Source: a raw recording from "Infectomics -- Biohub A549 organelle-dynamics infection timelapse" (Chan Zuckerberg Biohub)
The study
Live human lung adenocarcinoma cells (A549) carrying fluorescent reporters were imaged in 3D over time on a combined label-free and light-sheet microscope. With this marker pair, 81 fields each were filmed of uninfected cells (well B2), Dengue virus at MOI 5 (B3) and Zika virus at MOI 5 (B4). The collection was made to record organelle and cell dynamics during infection.

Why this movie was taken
It is one of the Zika fields, not chosen for what it shows, and may be uneventful. Left panel: fluorescence, green = CAAX-mScarlet (plasma membrane), magenta = H2B-IFP (nucleus). Right panel: label-free phase of the same field, one plane. No channel reports which cells are infected. There are 11 frames, 120 min apart, from 5 h to 25 h after infection (taking the archive's 'hours post perturbation' as the first frame); 0.260 µm per pixel. Fluorescence is a projection that may not span the cells' whole depth, reduced in size, with fixed contrast and gamma 0.7; the brightest parts can saturate. Bleaching, drift and focus are uncorrected. Fields of one well can overlap, so they are not independent replicates.

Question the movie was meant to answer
How do the shape, membrane, nuclei and number of cells in a Zika-exposed culture behave over this period, and does anything differ from uninfected or Dengue-exposed fields?

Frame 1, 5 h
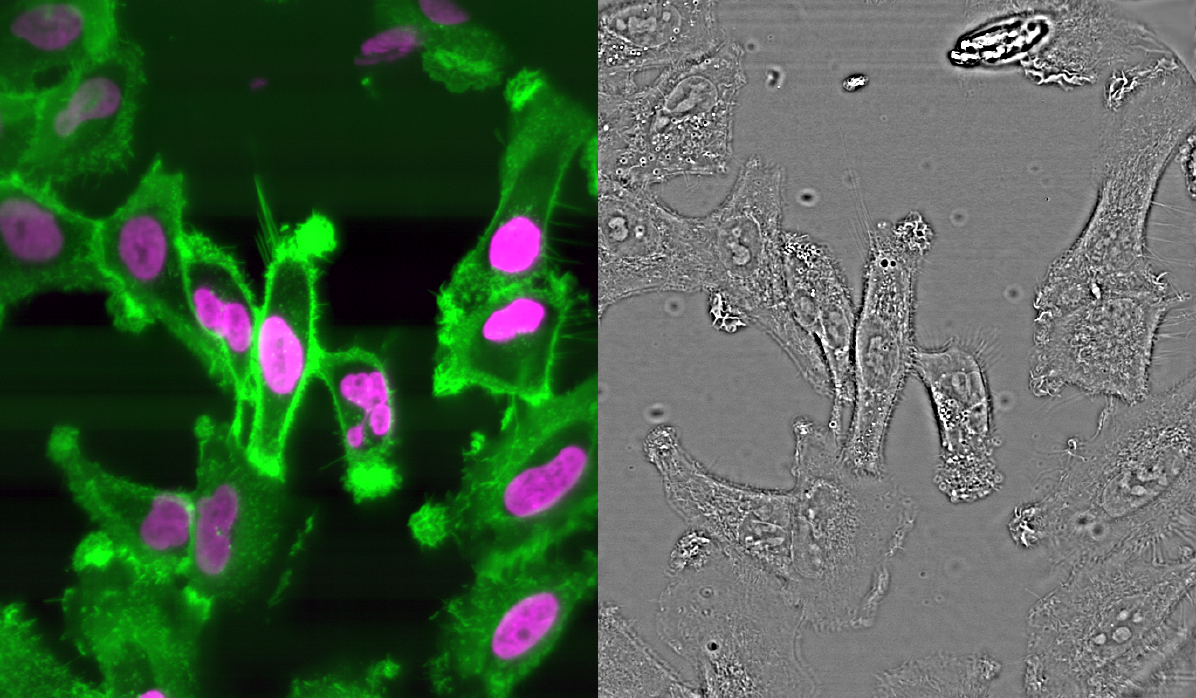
These are A549 lung carcinoma cells, migratory epithelial cells that still divide. CAAX-mScarlet is lipid-anchored to the inner face of the plasma membrane, so it outlines ruffles, filopodia and contacts; H2B-IFP is built into nucleosomes and reports chromatin shape. Zika virus enters by endocytosis and, as known from other work, copies its RNA on remodelled ER membranes, with new virions usually released from roughly 12 to 24 h. The movie therefore asks whether adhesion, nuclear form or survival changes as that cycle proceeds, although nothing here marks which cells are infected.

At 5 h the culture is sparse and most cells look viable: they are attached and spread or elongated, with nucleoli visible in phase. Membrane is concentrated in ruffled tufts at cell ends, consistent with actin-driven protrusion, and the fine straight fibres beside the central spindle-shaped cell are either filopodia or retraction fibres left as its edge withdrew. Its neighbour carries a multilobed nucleus with a thin chromatin strand joining two lobes, probably the legacy of a faulty mitosis in this aneuploid line; 5 h is early to blame the virus. Another neighbour has a two-lobed or paired nucleus. No condensed mitotic chromosomes are evident. One compact, highly refractile body near the top may be a rounded or dying cell.

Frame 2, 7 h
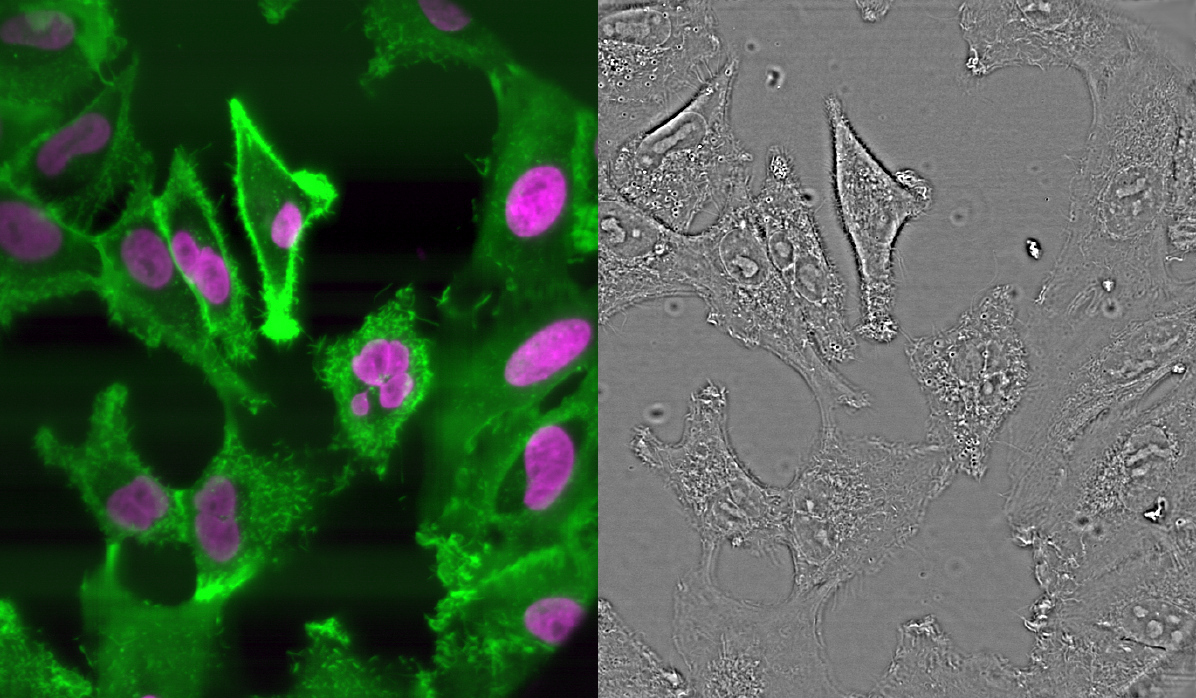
The cells are actively remodelling adhesion and moving, with no clear cytopathic response. The multilobed cell has let go of its spindle-shaped neighbour and spread, exchanging one dense ruffled end for many short membrane projections around its body. Its chromatin lobes draw together yet stay smooth-edged, which argues against apoptotic fragmentation and supports an older, tolerated nuclear defect.

The triangular cell above it is probably the former spindle cell, since it keeps strong CAAX signal and ruffled ends; its much smaller nuclear profile, perhaps from a changed nuclear tilt or shape, leaves that identity uncertain after two unobserved hours.

The pair on the right has apparently spread toward its neighbours: its compact, bright nuclei become broader and dimmer, as expected when actomyosin and adhesions flatten a cell. Recovery after division could explain this, but no mitosis was seen. The refractile cell at the top is gone from view; whether it detached, migrated or re-spread is unknown. Nothing here is specific to Zika.

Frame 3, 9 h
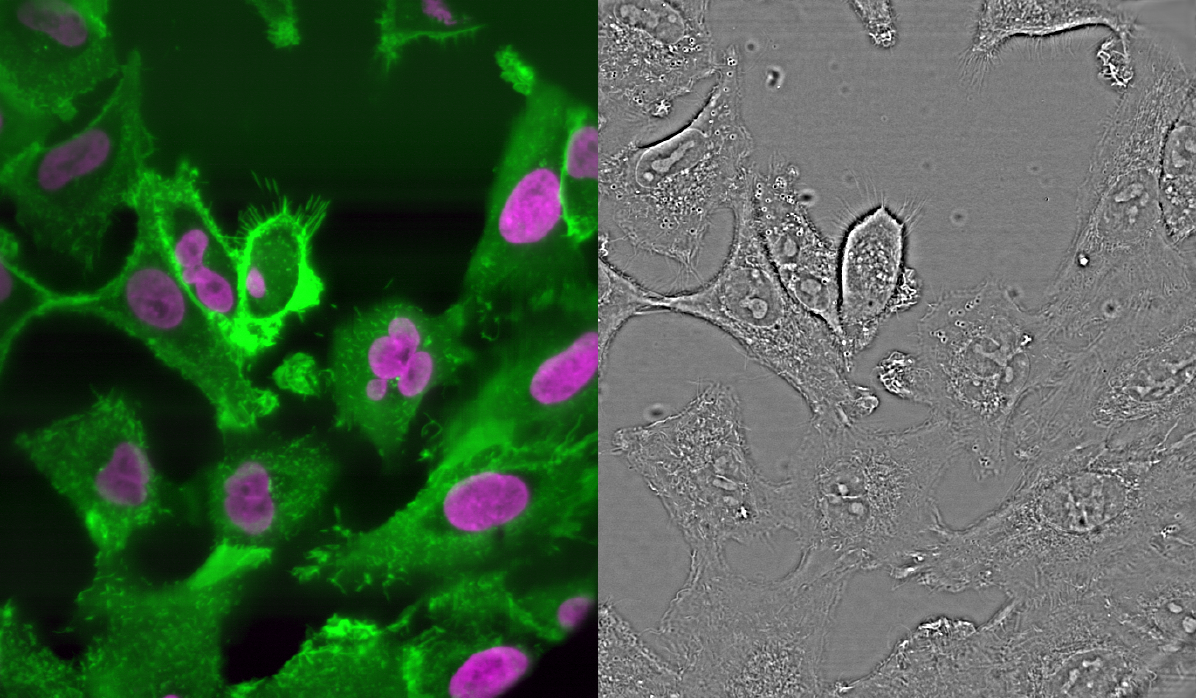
The cells keep exchanging protrusion for contraction, with no sign yet of a toxic response. The triangular cell has drawn in its long tip and become a thick, compact oval beside its bilobed neighbour. Fine straight fibres along the vacated side are probably retraction fibres, though some may be filopodia. Its H2B profile is now smaller and pushed to one edge, perhaps because the projection misses part of a tall cell; chromatin shrinkage cannot be excluded.

The multilobed cell does the opposite: it flattens and its surface projections become sparse, as expected if folded membrane is used for spreading. Its lobes rearrange but stay smooth, which again favours a tolerated defect. A lower right cell advances into the gap with its nucleus following, so traction remains intact. On the left, two cells stay joined by a thin, stretched bridge.

A ruffled tuft without chromatin beside the multilobed cell could be a lamellar tip or a shed fragment. No mitosis or nuclear fragmentation is visible.

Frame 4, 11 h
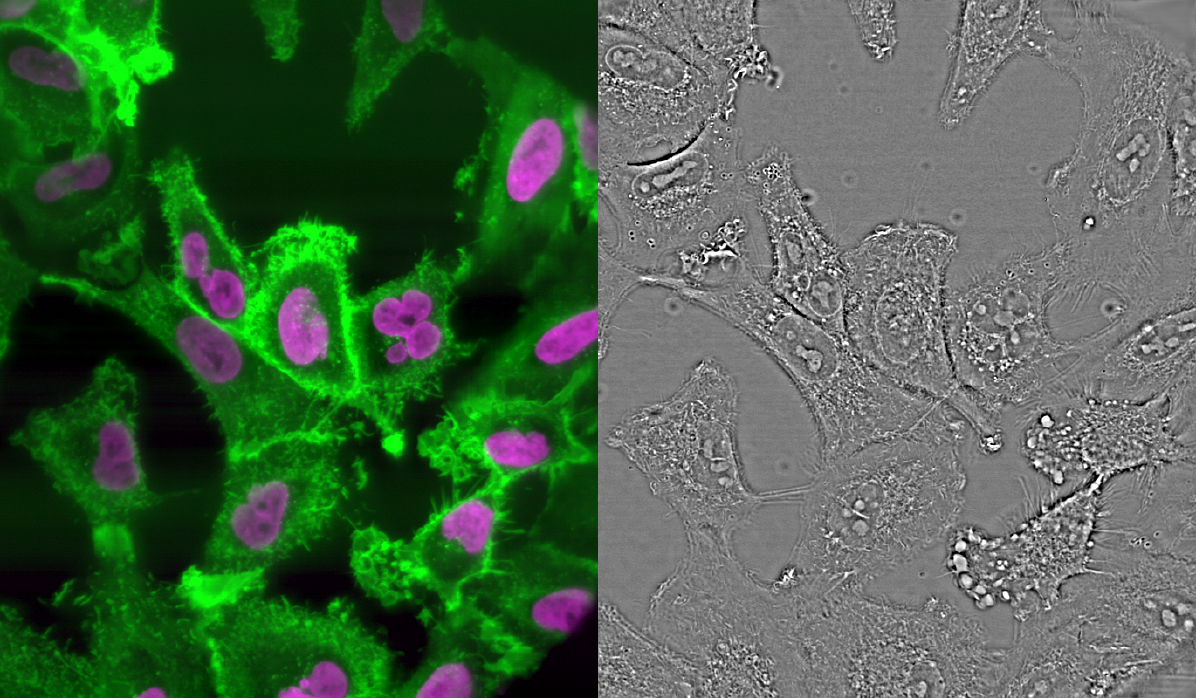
One cell on the right has probably divided, so at least one cell here appears able to finish mitosis at 11 h, though its infection status is unknown. Where one broad cell with a large oval nucleus lay, two smaller cells now sit side by side, joined by a narrow membrane connection. Each has a smaller, irregular nucleus, as expected when chromatin is still decondensing and the envelope expanding. Clustered round blebs at one end of each fit cortical contractility during division and early re-spreading, and the straight fibres along their sides are probably retraction fibres. Apoptotic blebbing is less likely because neither nucleus is fragmented, but metaphase and furrowing fell between frames.

The compact oval cell has re-spread, with a ruffled front, a thin tail and close contacts to its bilobed and multilobed neighbours. Its full-sized nucleus favours incomplete projection at 9 h over chromatin shrinkage. The multilobed nucleus stays smooth-edged.

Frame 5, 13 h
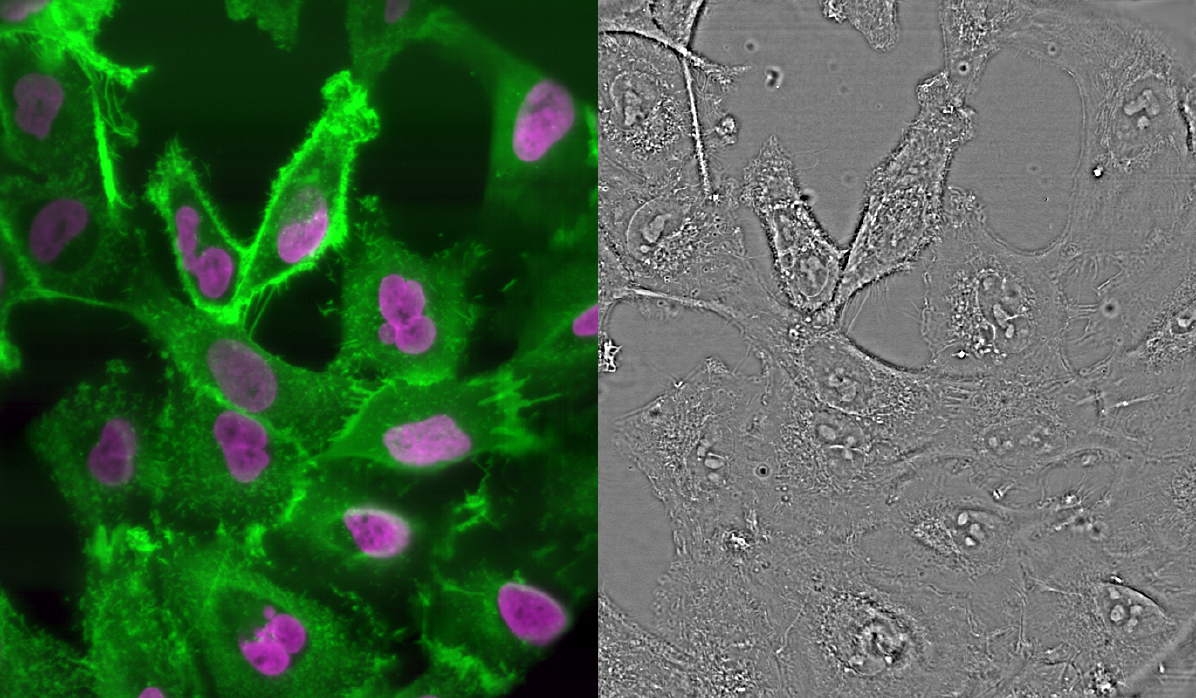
The probable daughter cells have flattened and re-established adhesion, which strengthens the case for a completed division and weakens apoptosis. Their clustered blebs are gone, both now form thin sheets with fine straight fibres at their edges, and phase shows distinct nucleoli. The upper daughter's nucleus is broad; the lower one's profile is about a fifth smaller at similar H2B brightness, probably because that cell has spread less.

The formerly oval cell has migrated away from its multilobed neighbour, leading with a ruffled front toward the cells above. Its rear stays anchored beside the bilobed cell, with straight retraction fibres spanning the gap it opened. The multilobed cell, freed from that contact, spreads further while its lobes pack together, still smooth-edged.

A lower cell, now more fully in view, also has a lobed nucleus with small outlying chromatin pieces. It remains flat and attached, so micronuclei are likelier than apoptosis. Granules crowd around some nuclei, but they cannot be assigned to Zika replication sites without a viral marker.

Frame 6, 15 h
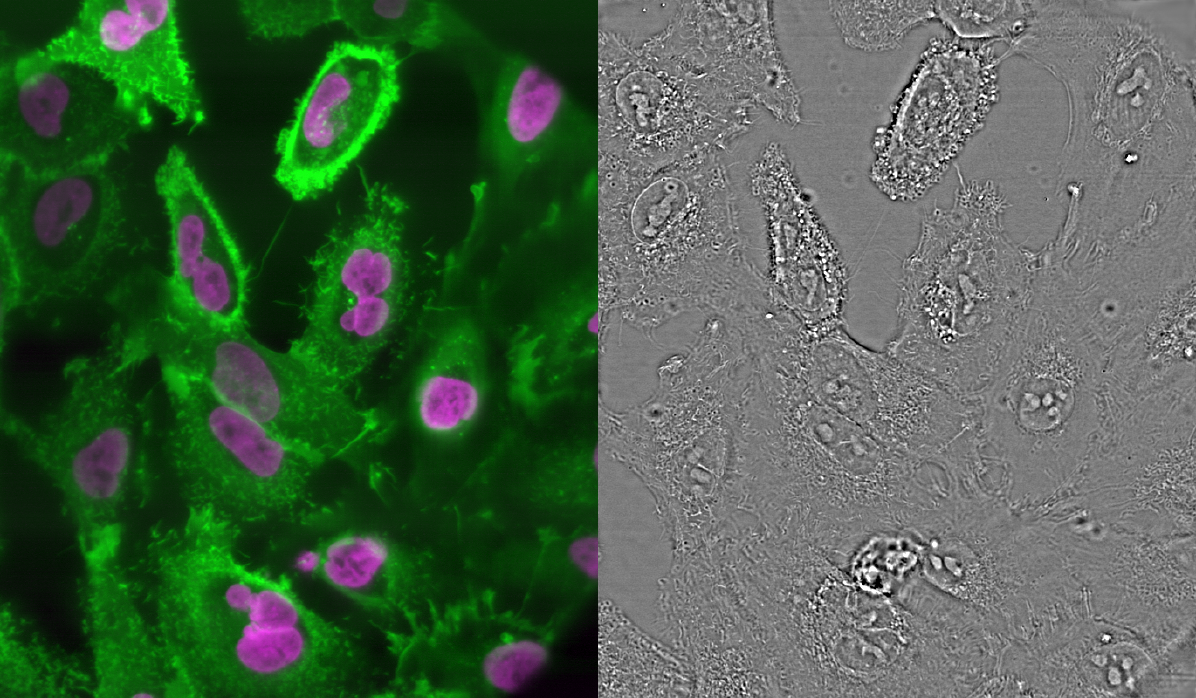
The migrating cell has released its rear: it now lies against the upper cells as a thick, contracted oval, its membrane densely folded around the rim. One long, thin fibre runs back toward the bilobed cell, probably a membrane tether drawn out as their contact broke. Its nucleus is kidney-shaped, curving around a pocket rich in CAAX puncta. In other Zika-infected cells, remodelled ER gathered beside the nucleus indents it into a bean shape (PMC8699624), but a centrosome and Golgi pressing on the nucleus of a contracted cell could do the same.

The multilobed cell narrows again and regains surface projections, its lobes still smooth.

The upper daughter's nucleus becomes rounder and about a fifth smaller in profile while keeping its nucleoli and much the same H2B brightness, so the cell has probably narrowed its base; it is not in mitosis. Beside the lower daughter's intact nucleus, a small chromatin body appears next to a new cluster of refractile, vacuole-like structures. This could be a micronucleus with local vacuolation, or debris from a dying cell, perhaps engulfed; it is a change to follow, not proof of viral injury.

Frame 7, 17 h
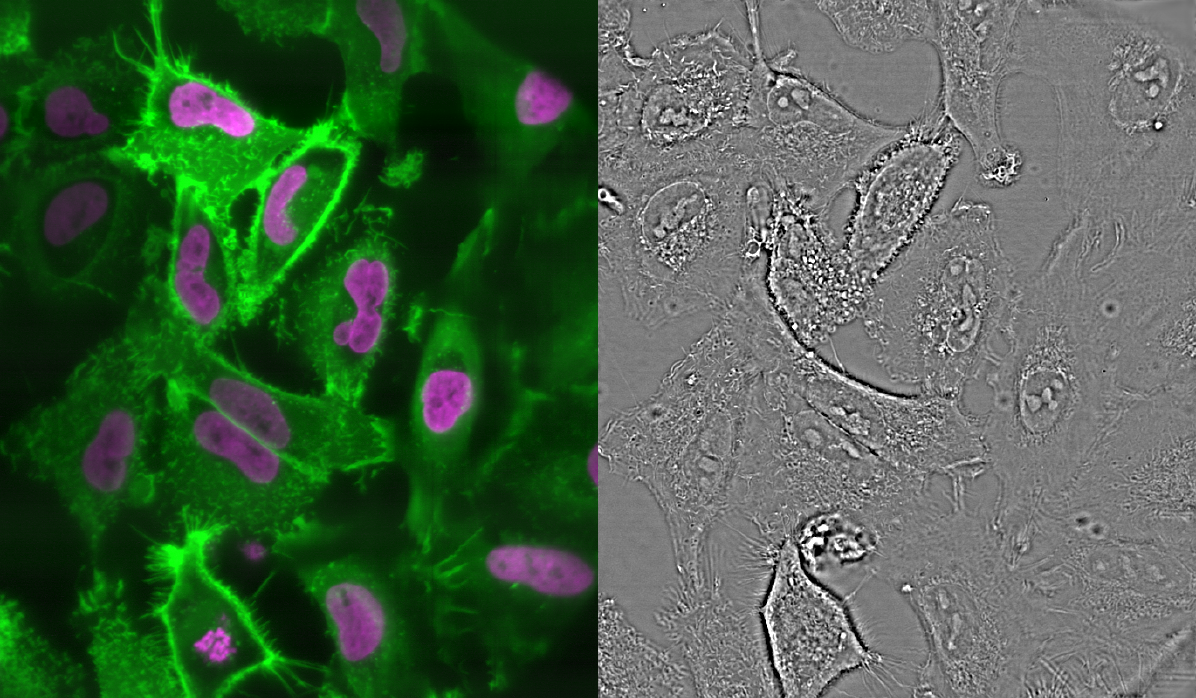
A lower cell has probably entered mitosis. Its H2B signal is condensed into a small, ragged cluster of bright clumps, and phase no longer shows a nucleus with nucleoli, as expected in prometaphase after envelope breakdown. The cell has contracted to an angular body bristling with straight fibres, fitting incomplete mitotic rounding on retraction fibres. Apoptotic chromatin collapse remains possible, but no blebbing accompanies it. This may be the lobed-nucleus cell with chromatin fragments, but its identity is uncertain.

The refractile, vacuolated cluster and its small chromatin body have moved together away from the probable lower daughter, whose nucleus stays intact, so debris from a dead cell is now likelier than a micronucleus.

The migrating cell has reversed and rejoined the bilobed cell, while a bright-nucleus neighbour has come down from the upper edge to contact both. Its nucleus still curves round the puncta-rich pocket, so the indentation persists through movement, without distinguishing Golgi and centrosome from Zika-remodelled ER.

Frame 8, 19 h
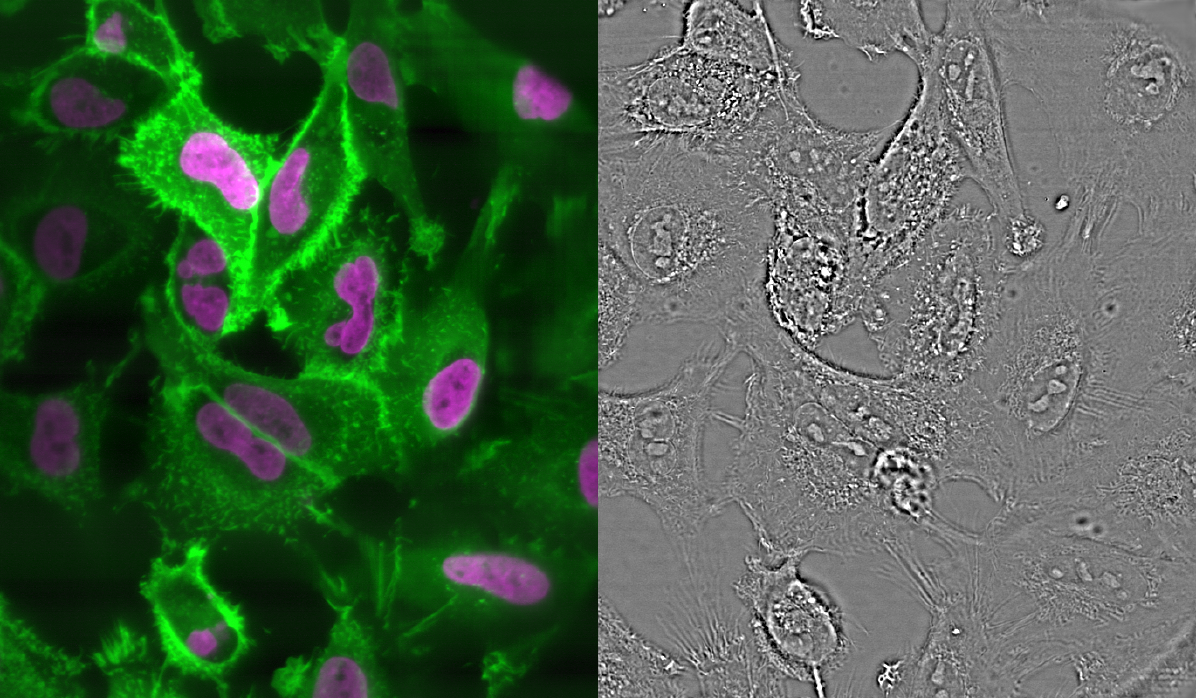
The lower cell has left its condensed-chromosome state: the ragged H2B clumps are replaced by a small, smooth-edged, two-lobed chromatin mass in a contracted but attached cell. That fits exit from mitosis, with the sister perhaps below the field, where a straight process leads. Because no second daughter is visible, slippage without division remains possible, and the small nucleus leaves apoptosis open, although a contracted cell may hold chromatin outside the projected depth.

The bilobed cell has shortened, and its lobes now lie apart with faint chromatin between them and a small body alongside. The cell has no visible furrow, so contraction separating existing lobes is likelier than a division missed between frames.

The bright-nucleus cell and its kidney-nucleus neighbour have tightened their contact. As the latter broadens, its nuclear indentation opens, favouring mechanical deformation over a fixed viral structure, though not excluding one.

The refractile cluster has moved onto the paired cells, and its chromatin body is now very faint, consistent with a corpse remnant being degraded or carried partly out of the imaged depth. Most other cells stay flat with nucleoli, so widespread cytopathic injury is not apparent.

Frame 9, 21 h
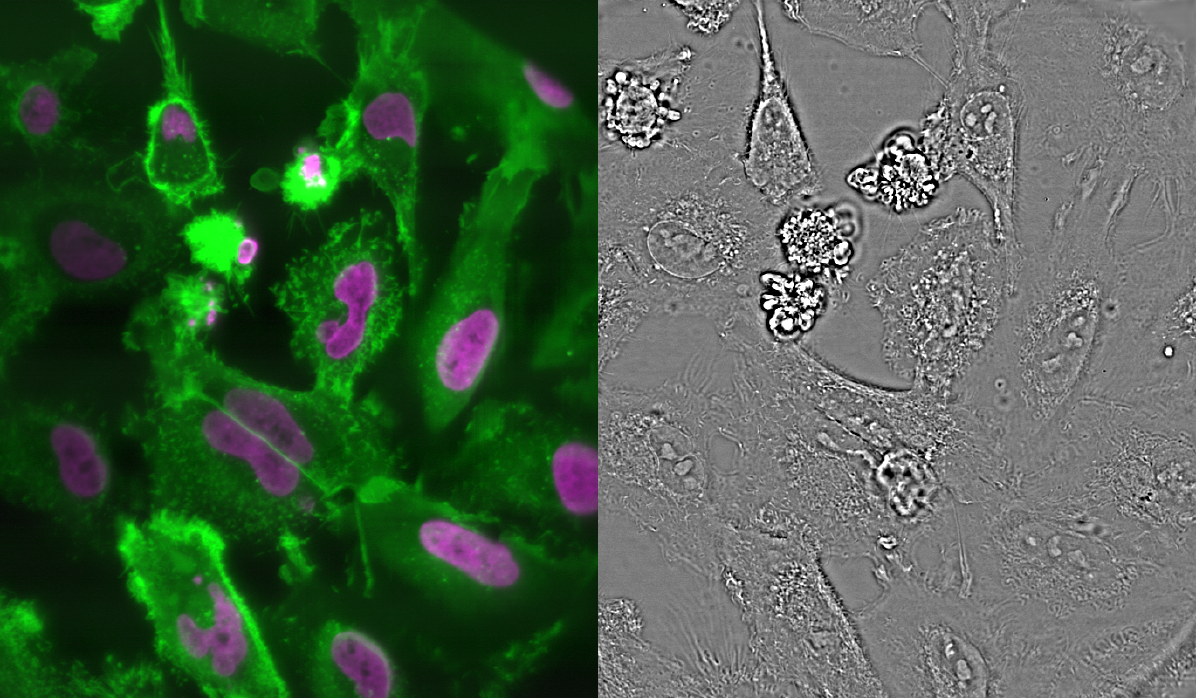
Three cells have probably died together by apoptosis. The bright-nucleus, kidney-nucleus and bilobed cells, attached and touching at 19 h, are replaced by three shrunken bodies covered in blebs. H2B has collapsed into a bright clump in one, a ring-like body in another and scattered fragments in the third. Such chromatin collapse with blebbing suggests caspase-driven breakdown and cortical contraction, and argues against mitotic rounding. Dense CAAX signal reflects membrane gathered onto contracted bodies.

Zika can kill A549 cells, but at a lower dose other work saw no visible death at 24 h and most of it by 48 h (PMC8265652), so 21 h would be early. Local stress or imaging damage could also kill adjoining cells, and their infection status is unknown. A fourth, heavily blebbed cell at the left edge keeps a small, unfragmented nucleus, so its fate is unclear.

The lower cell has probably re-spread with one large, lobed nucleus and small chromatin pieces, favouring failed division over apoptosis, unless another cell moved in. The multilobed and paired cells remain attached with smooth nuclei, so injury is patchy.

